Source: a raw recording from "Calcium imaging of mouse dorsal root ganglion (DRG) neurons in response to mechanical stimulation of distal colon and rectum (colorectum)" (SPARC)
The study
The authors keep the mouse colorectum, spinal nerves and T12 to S1 DRGs connected ex vivo in warm Krebs solution, and image sensory neurons while the colorectum is distended, sheared by flow or exposed to chemicals, to map which afferents respond and in which ganglia.

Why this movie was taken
It is one of many recordings across ganglia, mice and stimuli, not chosen for what it shows. It films the L5 DRG of a female mouse, 20.1 weeks, zymosan group. The file name indicates mucosal shear (fluid flow along the colorectal lining); onset times are not recorded. VGLUT2 neurons express GCaMP6f (brighter when calcium rises); only a small share of a ganglion's neurons serve the colon. Top: widefield fluorescence, reduced in size. Bottom: the same field aligned, showing each spot's rise over baseline relative to its surroundings (black none, white 4%), lightly smoothed; it hides field-wide changes, and focus shifts, movement, debris or dust can light it up. 175 frames, listed as 0 to 34.8 s, one kept in 12, so brief events can be missed. The recorded frame rate does not fit the file; scale unknown.

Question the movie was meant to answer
Do any neurons in this ganglion change their calcium signal during mucosal shear, and if so, which and when?

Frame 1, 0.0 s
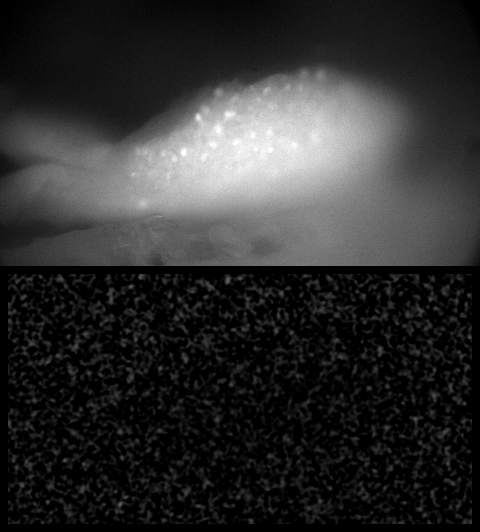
The L5 ganglion holds the cell bodies of sensory neurons whose axons split, one branch running to peripheral tissue and the other to the spinal cord. Several dozen compact somata stand out along its upper and near-root side, while deeper or out-of-focus cells merge into a diffuse glow. The pale cords at the tapered end are probably spinal nerve or root.

When fluid shears the colorectal lining, mechanosensitive endings there can depolarize and fire. Spikes that reach or invade the soma open voltage-gated calcium channels, and GCaMP6f reports the calcium entry. In a very similar mouse preparation, single spikes usually raised soma fluorescence by more than 3%, and it returned to baseline in 1–2 s (PMC6513768). VGLUT2 marks most glutamatergic afferents, so many labelled cells here presumably serve skin, muscle or joint and should ignore the colon. In that study only 7 of 791 colorectal afferents lay in L5, and all seven were high-threshold distension cells; none was a shear-responsive type. Few or no responders would therefore be the expected result. Intracolonic zymosan makes mice hypersensitive to distension (PMC3477568); whether it has changed these afferents is unknown.

At present no neuron shows a calcium rise above baseline: the change map contains only fine speckle, with no soma-sized spot. The brighter somata may simply carry more indicator, lie closer to focus or have higher resting calcium, so their brightness does not mean they are firing.

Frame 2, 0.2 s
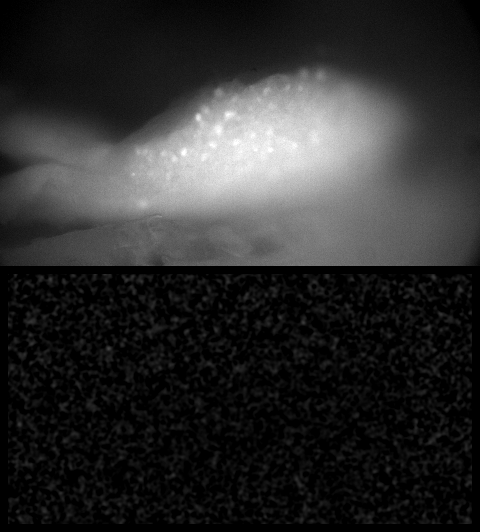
The L5 neurons remain quiet over this interval: the same somata stand out at the same relative brightness, and none shows a soma-sized calcium rise. The change map's speckle rearranges and weakens across the whole field, including areas with no ganglion cells, so it is noise (the first sample has fewer neighbours to be averaged with) and not neurons turning calcium off.

This fits afferents resting before shear begins, or cells whose endings are not in the colon, and two samples cannot tell these apart. Quiet here also does not mean strictly no spikes. Single spikes are usually large enough to see in DRG somata (PMC6513768), but in about half of low-threshold large-fibre neurons a single spike gave no detectable calcium transient (work cited in PMC6709205), and glow from deeper labelled cells dilutes any rise. A spike or burst in a small, in-focus cell should be easy to detect.

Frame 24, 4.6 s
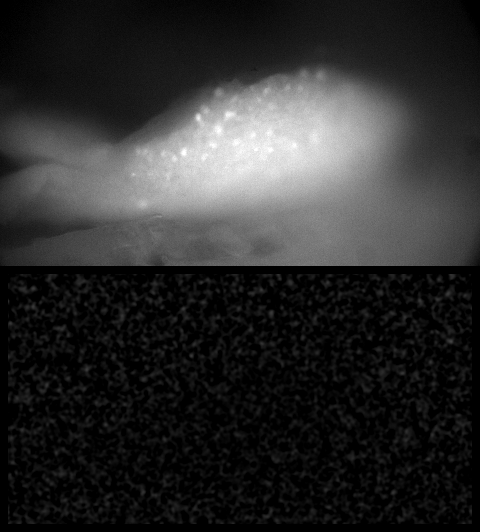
The L5 neurons stay at resting calcium through this stretch: no soma brightens relative to its neighbours, and no soma-sized spot in the change map persists from one moment to the next. The flicker is if anything weaker over the bright ganglion than over areas without cells, as photon noise would be, so it does not report firing.

The longer quiet period adds something to the first glimpse. In DRG somata a spike's calcium signal usually takes 1–2 s to fade (PMC6513768), so it would span several samples here; irregular bursts, and most isolated spikes, in the sharply visible cells now look unlikely. Fast, perfectly regular firing could still hide as a steady plateau counted as baseline. This does not argue against zymosan sensitization, which can lower an ending's threshold or enlarge its response without making the cell fire at rest. The tissue is also mechanically still, which fits a baseline before flow, so these cells cannot yet be called unresponsive.

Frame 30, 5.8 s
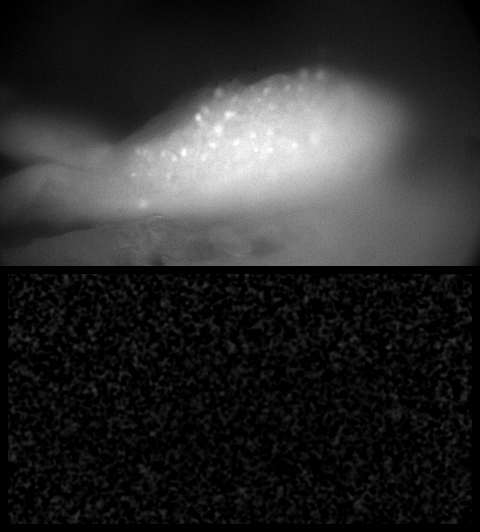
The L5 neurons remain at resting calcium: each recognizable soma keeps its brightness relative to its neighbours, and no soma-sized rise carries over from one sample to the next. The faint patches that come and go are no stronger over the ganglion than over the cell-free surroundings, so they do not report firing.

The ganglion itself, still until now, begins to shift slightly from about 5.4–5.6 s, first one way and then back, by a few per cent of a soma's width. The organ and ganglion are joined by the spinal nerve, so fluid driven through the colorectum could tug on it; this may mark flow onset, although a few samples cannot prove it. The movement is too small to carry cells out of view. If shear has begun, any L5 colonic afferents in focus are not responding at once, or fire too little to load the soma with calcium.

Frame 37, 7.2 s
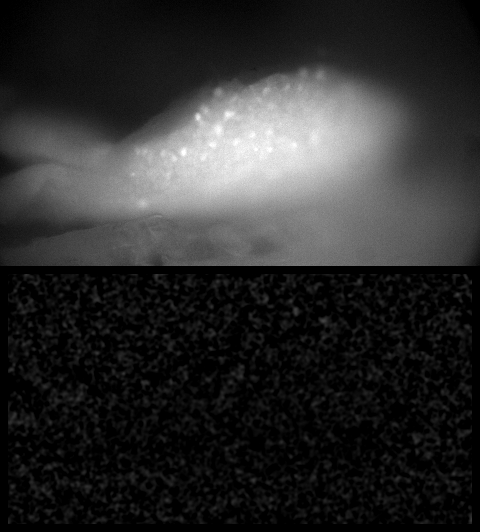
The L5 neurons are still at resting calcium while the ganglion is now being rocked: it jerks back and forth by up to about 5% of a soma's width and settles between jerks. In other shear recordings of this dataset a still ganglion starts moving in the same abrupt way, whereas distension moves it in four steps, so this motion probably marks flow through the colorectum beginning at about 5.6 s. No recognizable soma develops a rise that builds or persists, so none responds to the probable onset.

By the end of the interval, two slightly stronger flecks appear just beyond the ganglion's upper edge and a faint streak lies near the bright upper cluster of somata. They coincide with one of the larger shifts, and the flecks lie off the clearly visible cell bodies, so movement explains them better than firing.

Even during flow, a colonic afferent with its soma deep in the ganglion could fire unseen, because its small calcium signal would be blurred into the surrounding glow.

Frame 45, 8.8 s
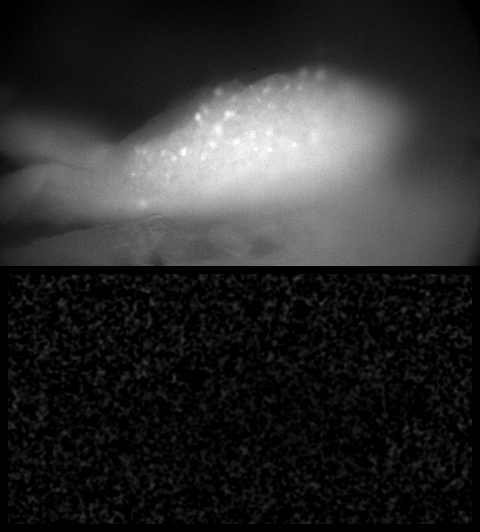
The L5 neurons stay at resting calcium as the rhythmic tugging continues: the recognizable somata keep their relative brightness, and no soma-sized rise appears or builds. The faint streak near the upper cluster and the flecks beyond the ganglion's edge do not persist, leaving only speckle that is no stronger over the cells than over cell-free areas. This supports movement or noise as their source. Calcium from even a single spike usually takes 1–2 s to clear in these somata (PMC6513768), so signals that vanish between samples do not behave like firing neurons.

If the movement does mark flow, about three seconds of it have now passed. Both a sustained response and a brief burst at flow onset in a sharply visible neuron look unlikely, since either should have left its soma brighter for several samples. Afferents below focus, or firing too weakly to load the soma, could still have been missed.

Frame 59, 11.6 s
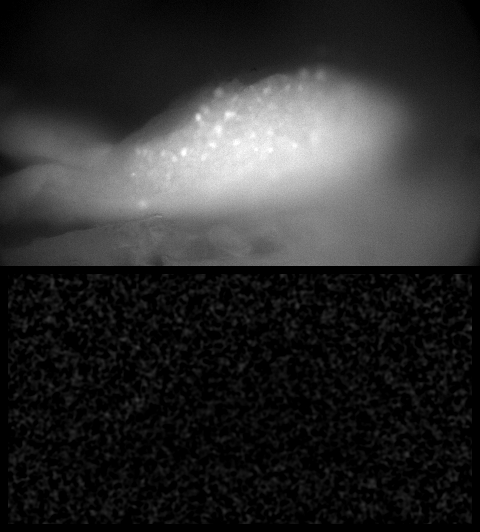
The L5 neurons remain at resting calcium: no soma brightens relative to its neighbours, and no soma-sized rise builds or carries over between samples. The small jerks of the ganglion continue, and slight frame-to-frame differences in how crisp the small somata look fit that movement; none is a lasting loss of signal that would suggest calcium recovering after a burst.

The speckle stays weaker over the brightly labelled ganglion than over the dim surroundings. Brighter tissue gives proportionally less photon noise, which makes the silence of the visible cells a little more convincing, although glow from deeper neurons still dilutes any single soma's rise.

If the tugging comes from flow, about six seconds of shear have produced no visible response, so the in-focus cells probably either do not innervate the colon or are not driven hard enough to load their somata with calcium.

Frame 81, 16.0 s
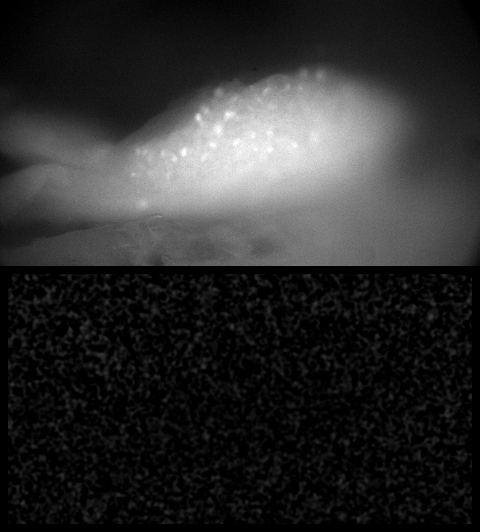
The L5 neurons stay at resting calcium for another four seconds or so of gentle tugging. The recognizable somata keep nearly the same relative brightness, and no soma-sized rise appears or persists. The strongest faint patch, at about 15.6–15.8 s, lies over the dark, cell-free area above the ganglion, spans several somata, and spreads toward the cord as it fades. A patch that wanders outside the tissue is more likely something suspended in the bath than noise, and it is not a neuron.

The change map would hide many neurons brightening together, but the ganglion's overall glow does not increase either; it falls by well under 1%, as slow bleaching would. That argues against a large, shared calcium rise, such as widespread depolarization of the ganglion, although a small one could go unnoticed.

If flow began near 5.6 s, it has now lasted about ten seconds, and a delayed or slowly building response in the surface cells is becoming less likely.

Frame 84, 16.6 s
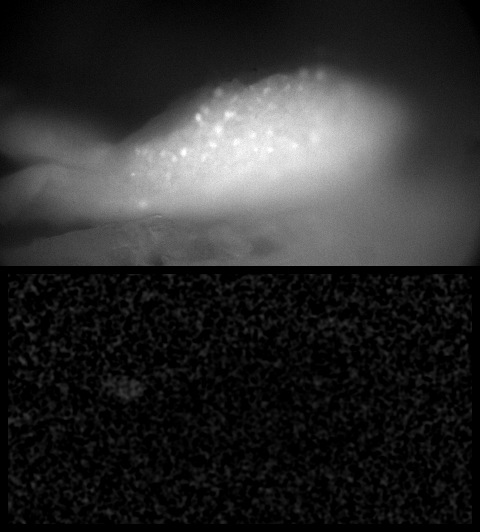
The L5 neurons stay at resting calcium: every recognizable soma keeps its brightness, and none shows a rise of its own. The one clear signal is a faint patch that travels from the cell-free area toward the dark notch where the cord meets the ganglion, covering several soma widths in about 0.4 s. It spans several somata itself, lies off the visible cell bodies, and becomes more compact and brighter as it reaches the notch.

A firing neuron should brighten in place, because calcium fills a fixed soma. Even a deep cell blurred by the tissue above it would keep its centre. A drifting signal therefore fits something suspended in the bath and passing through the light path, probably out of focus, better than an afferent responding to shear. Its path continues that of the patch seen over the cell-free area a second earlier, so both are probably one object. If the patch settles over one soma and then decays there, this reading would need revisiting.

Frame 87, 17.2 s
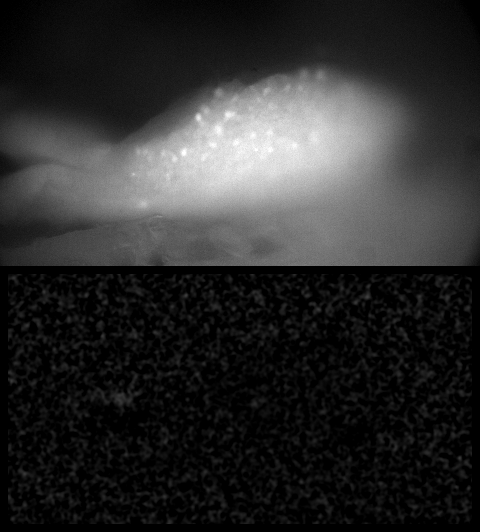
The L5 neurons still show no clear response. The recognizable somata keep their relative brightness, and the faint patch beside the tapered end does not settle onto any of them. It broadens briefly, then shifts a little farther into the notch, shrinking and dimming as it goes. A neuron clearing calcium after a burst should fade in place with a fixed centre, so the wandering centre and changing outline still favour material drifting in the bath. Slight movement of the cord's edge could also contribute.

By the end, a very faint, roughly soma-sized spot appears among the mid-ganglion cell bodies, where the speckle is usually weak. It is barely above noise and has no earlier counterpart. A real calcium rise from firing should stay at that cell or strengthen over the next samples, so for now it is only a place to watch.

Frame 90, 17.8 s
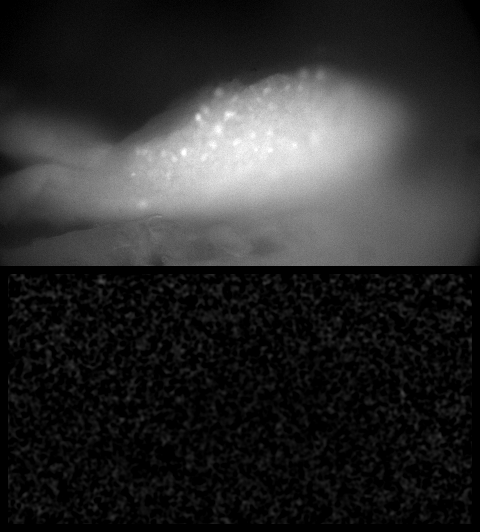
The L5 neurons remain at resting calcium. The watched mid-ganglion spot does not persist, and no recognizable soma visibly brightens, so it was probably noise. The patch in the notch shifts slightly toward the ganglion, breaks up and is lost within about half a second, without ever settling on a cell body. That continues to favour material drifting through the bath or slight tissue movement over an afferent clearing calcium.

A second, weaker spot lies among the near-root somata, fairly steady for two or three samples and then almost gone. Holding its place is what a weakly firing neuron would do, but its fluorescence there does not leave the noise, and it fades within a fraction of a second, whereas a spike's calcium signal usually takes 1–2 s to clear in DRG somata (PMC6513768). An area of reduced signal beside it seems to move in from the notch, so the same drift could have caused it. I would not count it as a response unless that cell brightens again, ideally more strongly.

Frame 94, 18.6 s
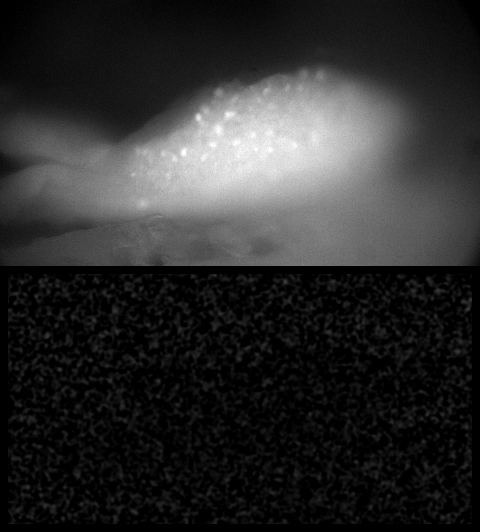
The L5 neurons remain at resting calcium, and the near-root soma I wanted to see brighten again does not. Its weak signal was therefore probably noise or part of the earlier drift, although a single brief discharge cannot be ruled out. The other recognizable somata keep their relative brightness, and none shows a rise that persists.

The only signal lasting more than one sample is a faint, compact spot that holds roughly its place for about half a second and is then lost in the flicker. It lies in the dark notch above the junction of cord and ganglion, off any visible cell body, so suspended material or slight tissue movement explains it better than calcium entering a neuron. It also shows that staying put for two or three samples, which I treated as neuron-like in the last note, is weak evidence unless the signal coincides with a soma. No visible afferent can yet be called shear-responsive.

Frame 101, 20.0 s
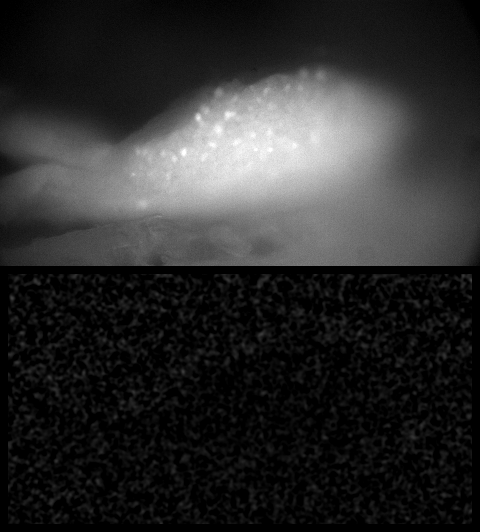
The L5 neurons remain at resting calcium: the recognizable somata keep their relative brightness, and none shows a rise that builds or persists. Only fine flicker remains, again weakest over the bright ganglion, and the signal in the notch does not return.

Neither the near-root nor the mid-ganglion soma I was watching brightens again. An afferent driven by continuing flow would probably fire repeatedly, so this further weakens the case that either was responding. The passing signals near the cord have left no lasting change in any neuron, as expected if they came from drifting material or slight movement.

The ganglion is still being tugged. If that is the flow, some fourteen seconds of shear have passed without a convincing response, so the in-focus cells most likely do not serve the colon or are colonic afferents that this shear does not drive above threshold.

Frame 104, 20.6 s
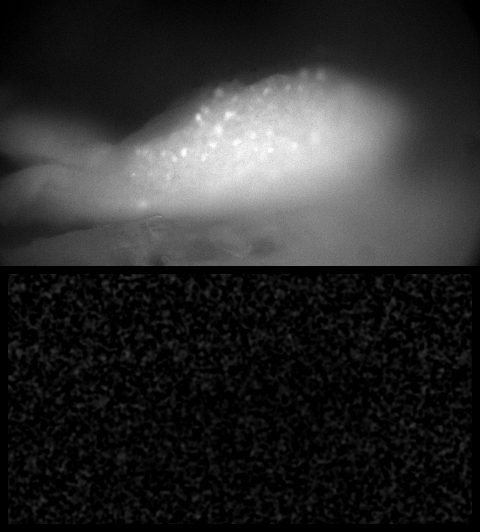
The recognizable L5 neurons remain at resting calcium over this further half second, and none shows a bright rise. The only hint lies at the tapered end, where one small, faint soma sits roughly 0.6–0.8% brighter than before, starting at about 20.0 s. It keeps to one soma-sized place, as calcium in a cell would. But a single spike usually gives more than 3% in DRG somata (PMC6513768), and a few samples this close to noise cannot show that it fired. It needs to last, or grow, to matter.

The faint patch on the cord near the notch appears only in the last sample and barely exceeds the flicker. It also lies off the visible cell bodies, so it is not evidence that an afferent has fired.

The tugging of the ganglion goes on, and no sharply visible neuron has begun a strong discharge in it. Firing in deeper cells could still go undetected.

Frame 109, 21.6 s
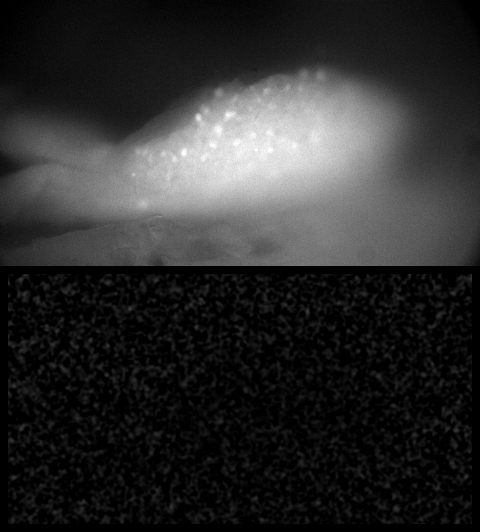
The L5 neurons remain at resting calcium: the recognizable somata keep their relative brightness, and none shows a rise that builds or persists. The faint patch on the cord near the notch is gone by the next sample, which supports reading it as flicker.

Another weak patch appears farther out, along the upper edge of the pale cord, is clearest for one sample and then nearly fades. That region should contain mainly axons and their glia, with no cell bodies visible. Labelled axons can carry GCaMP6f, but calcium entry during a spike is small and brief in such thin fibres, and a few active fibres among many would probably be lost in widefield glow. Slight movement of the cord's edge or noise is therefore likelier than afferent traffic, especially as no soma brightens with it. No shear response can be assigned to any visible neuron.

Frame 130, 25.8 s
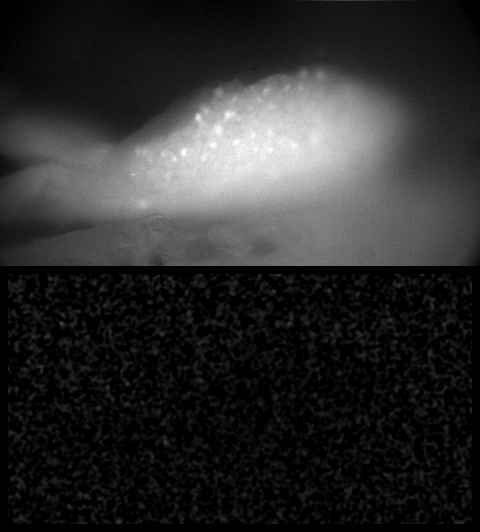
The sharply visible L5 neurons remain at a steady calcium level for another four seconds, and no strong soma-sized rise builds. The weak patch along the cord's upper edge does not return, which supports noise or slight movement over activity in its axons. The small soma at the tapered end still averages about 0.5% above its earlier level. A lasting local change is unlikely to be noise, but it neither grows nor shows the rise and 1–2 s fall of a spike's calcium signal, so a slight change in how that cell sits in focus fits as well as low-rate firing.

A neuron firing regularly and fast since before the recording could hold its calcium at a plateau, and that plateau would be counted as baseline. What the steadiness does argue against is a visible cell starting to fire strongly, stopping, or bursting irregularly, because its calcium should then change. Zymosan-induced tonic firing therefore cannot be excluded, but nothing here shows it. With the ganglion still rocking as if flow continues, no visible afferent has changed its activity in a way that could be assigned to shear.

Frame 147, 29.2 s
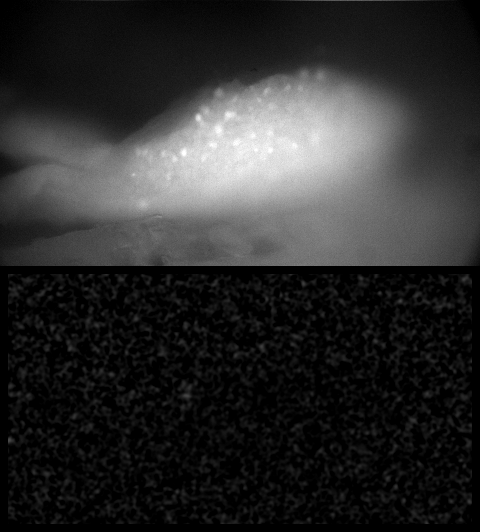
The rhythmic tugging of the ganglion stops at about 27.2 s, and the tissue comes to rest displaced by a few per cent of a soma's width, which probably marks the end of flow after nearly 22 s. No in-focus neuron fires at this off-step.

About one second later, from 28.2–28.8 s, a weak signal starts to build inside the ganglion, just to the root side of the bright upper cluster, and by 29.2 s it is clear of the flicker at roughly 0.5–1%. It keeps one centre but does not fall squarely on a sharply visible cell body, and it is wider than one.

Unlike the earlier signals in the notch, this one lies over ganglion tissue, where a deeper afferent could be loading its soma with calcium and scattering would widen its signal. But it begins after the probable flow has ended, so it is not a response to shear onset, and a slow tilt or settling of the tissue near the ganglion's edge could also produce it. If a neuron is firing, the signal should strengthen or decay around a fixed centre.

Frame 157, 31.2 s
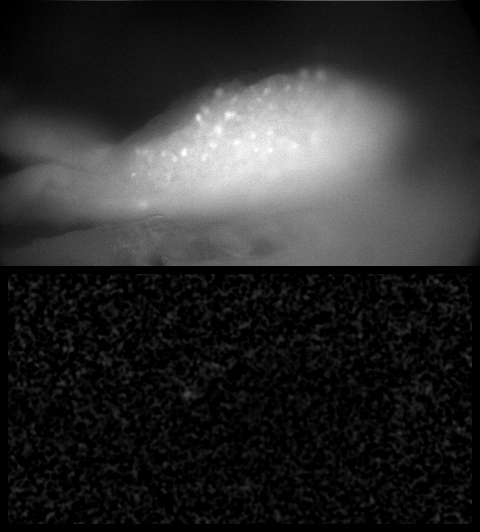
A patch of ganglion on the root side of the bright upper cluster stays slightly brighter, which might be a neuron below the surface at low activity. The signal persists for about two seconds around one fixed centre, weakening briefly midway and then returning. That steadiness weakens drifting material as the explanation, because calcium entering a fixed soma should brighten one place. The fluctuations are close to the noise, so a small steady rise fits as well as separate bursts.

The case remains tentative: the rise is only about 0.6–0.7%, and no sharply visible soma brightens there. The sharpness of the other somata has not changed, so a shift of focus across the whole ganglion is unlikely, but a local tilt near its edge as the tissue settles could do the same. The ganglion has been at rest since the tugging stopped, so even true activity here would follow the probable flow and not accompany it. All other sharply visible neurons remain at steady calcium.

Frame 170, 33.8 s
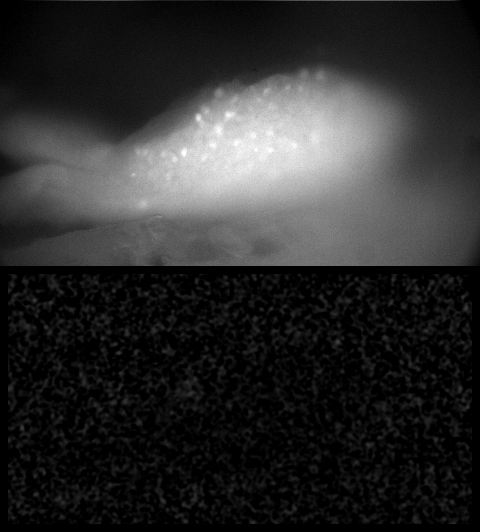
The candidate on the root side of the bright upper cluster may still be a neuron with slightly raised calcium, but the evidence has not strengthened. Its faint patch spreads, tightens, sinks into the flicker at about 32.4–33.2 s and then returns in nearly the same place. Recurrence at one site over more than four seconds makes pure noise or a passing particle unlikely.

A small, fairly steady rise crossing in and out of the noise explains this without separate bursts. A deeper afferent firing at a low rate could produce that, yet the patch is some two to three times as wide as an in-focus soma, no distinct soma brightens there, and each single spike should add a visible step if the cell were near the surface. A slight tilt near the ganglion's edge, where the tissue came to rest in a new position, could do likewise.

The sharply visible neurons remain at steady calcium with the ganglion motionless, so no strong response or after-discharge is seen, and this weak candidate began too late to be assigned to shear onset.

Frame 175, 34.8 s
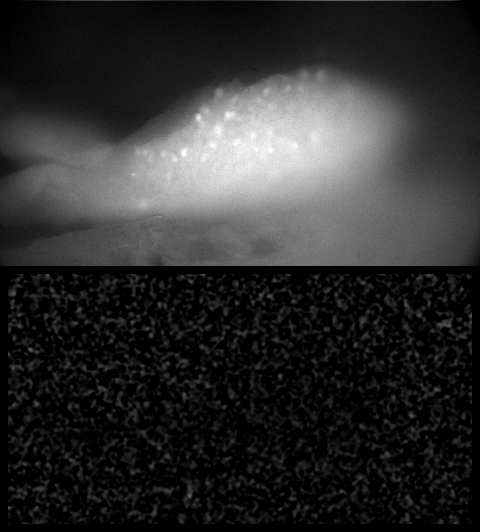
The candidate beside the bright upper cluster may still be a neuron with slightly raised calcium, but the recording ends without settling it. Its faint patch keeps one centre until 34.6 s. At 34.8 s the map's flicker strengthens across the whole field, including cell-free areas, because the last sample has fewer neighbours to be averaged with; the fluorescence at the site itself is still about 0.5% up, so calcium has not cleared.

The weak signal has now lasted over five seconds. Calcium from a spike usually clears from DRG somata in 1–2 s (PMC6513768), so a real rise this long would need continued calcium entry, probably from low-rate firing in a deeper soma. Yet it has a gradual onset, no clear decay, and more than a soma's width, so a slow tilt at the ganglion's edge after the tissue settled fits at least equally well. The small soma at the tapered end also stays about 0.7–0.9% up, again without spike-like steps.

The in-focus somata otherwise stay at steady calcium. The movie therefore shows no clear neuronal response, only doubtful weak changes. One quiet recording at one focal level cannot show that L5 afferents are insensitive to shear.

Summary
The L5 ganglion houses sensory somata whose axons link peripheral tissue to the spinal cord. Shear that excites a colonic ending can send spikes toward the soma, where calcium entry brightens GCaMP6f. Here the sharply visible VGLUT2 neurons held steady relative brightness from 0 to 34.8 s, so none visibly started, stopped or markedly changed strong firing. Fast regular firing already under way, or activity in deep cells, could be missed.

The ganglion itself gives a likely clock for the stimulus. It was still until about 5.6 s, rocked by a few per cent of a soma's width until about 27.2 s, then came to rest slightly displaced. Three other shear recordings in the dataset show a similar stretch of movement of about 22 s, while a distension recording of this ganglion moves in four steps, so this probably marks the flow.

A patch drifted over the cell-free area into the notch between cord and ganglion at about 15.6–17.8 s, fitting suspended material better than a neuron. Two weak changes stayed in place: a small soma at the tapered end rose about 0.6% near 20.0 s, and a wider patch beside the bright upper cluster rose about 0.6–0.7% from 28.2–28.8 s. Both lasted to the end. Tilt or focus change could explain either.

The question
The movie answers largely in the negative for the cells in focus. Among some seventy sharp soma-sized sites, sample-to-sample noise is about 0.4% and no sample stands clear of it, whereas single spikes in such somata usually give more than 3% and take 1–2 s to fade (PMC6513768). A spike in most of these cells should have been seen even at one frame in 12, although haze dilutes the signal and some large neurons give less. The upper patch began about one second after the probable flow ended, and the tapered-end soma some fourteen seconds after it began; neither tracks the flow, so I would count neither as a shear response.

This fits earlier work, in which only 7 of 791 colorectal afferents lay in L5 and all seven were high-threshold distension cells (PMC6513768). The movie cannot say that no L5 afferent responds: flow timing is inferred, and deeper cells are blurred.

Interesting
1. The two weak late changes could be low-rate firing, in a deeper cell for the upper patch, but confidence is low. The upper patch is two to three soma widths across, has a gradual onset and lies where the tissue came to rest in a new position. Measuring both sites in all original frames, then repeating shear with optical sectioning, would test whether they are spike-like.

2. The tugging of the ganglion during probable flow could serve as a stimulus marker across the dataset. Confidence is fairly high, because the similar duration recurs in other shear recordings, but a logged pump signal would settle it.

3. The in-focus neurons show no irregular bursting despite the zymosan assignment. Perhaps sensitization changes evoked responses more than ongoing firing, or these cells do not supply the colon. Confidence is moderate for the absence of bursts and low for the explanation. Retrograde labelling from the colon, full-rate imaging and saline controls, with graded shear, would test it.

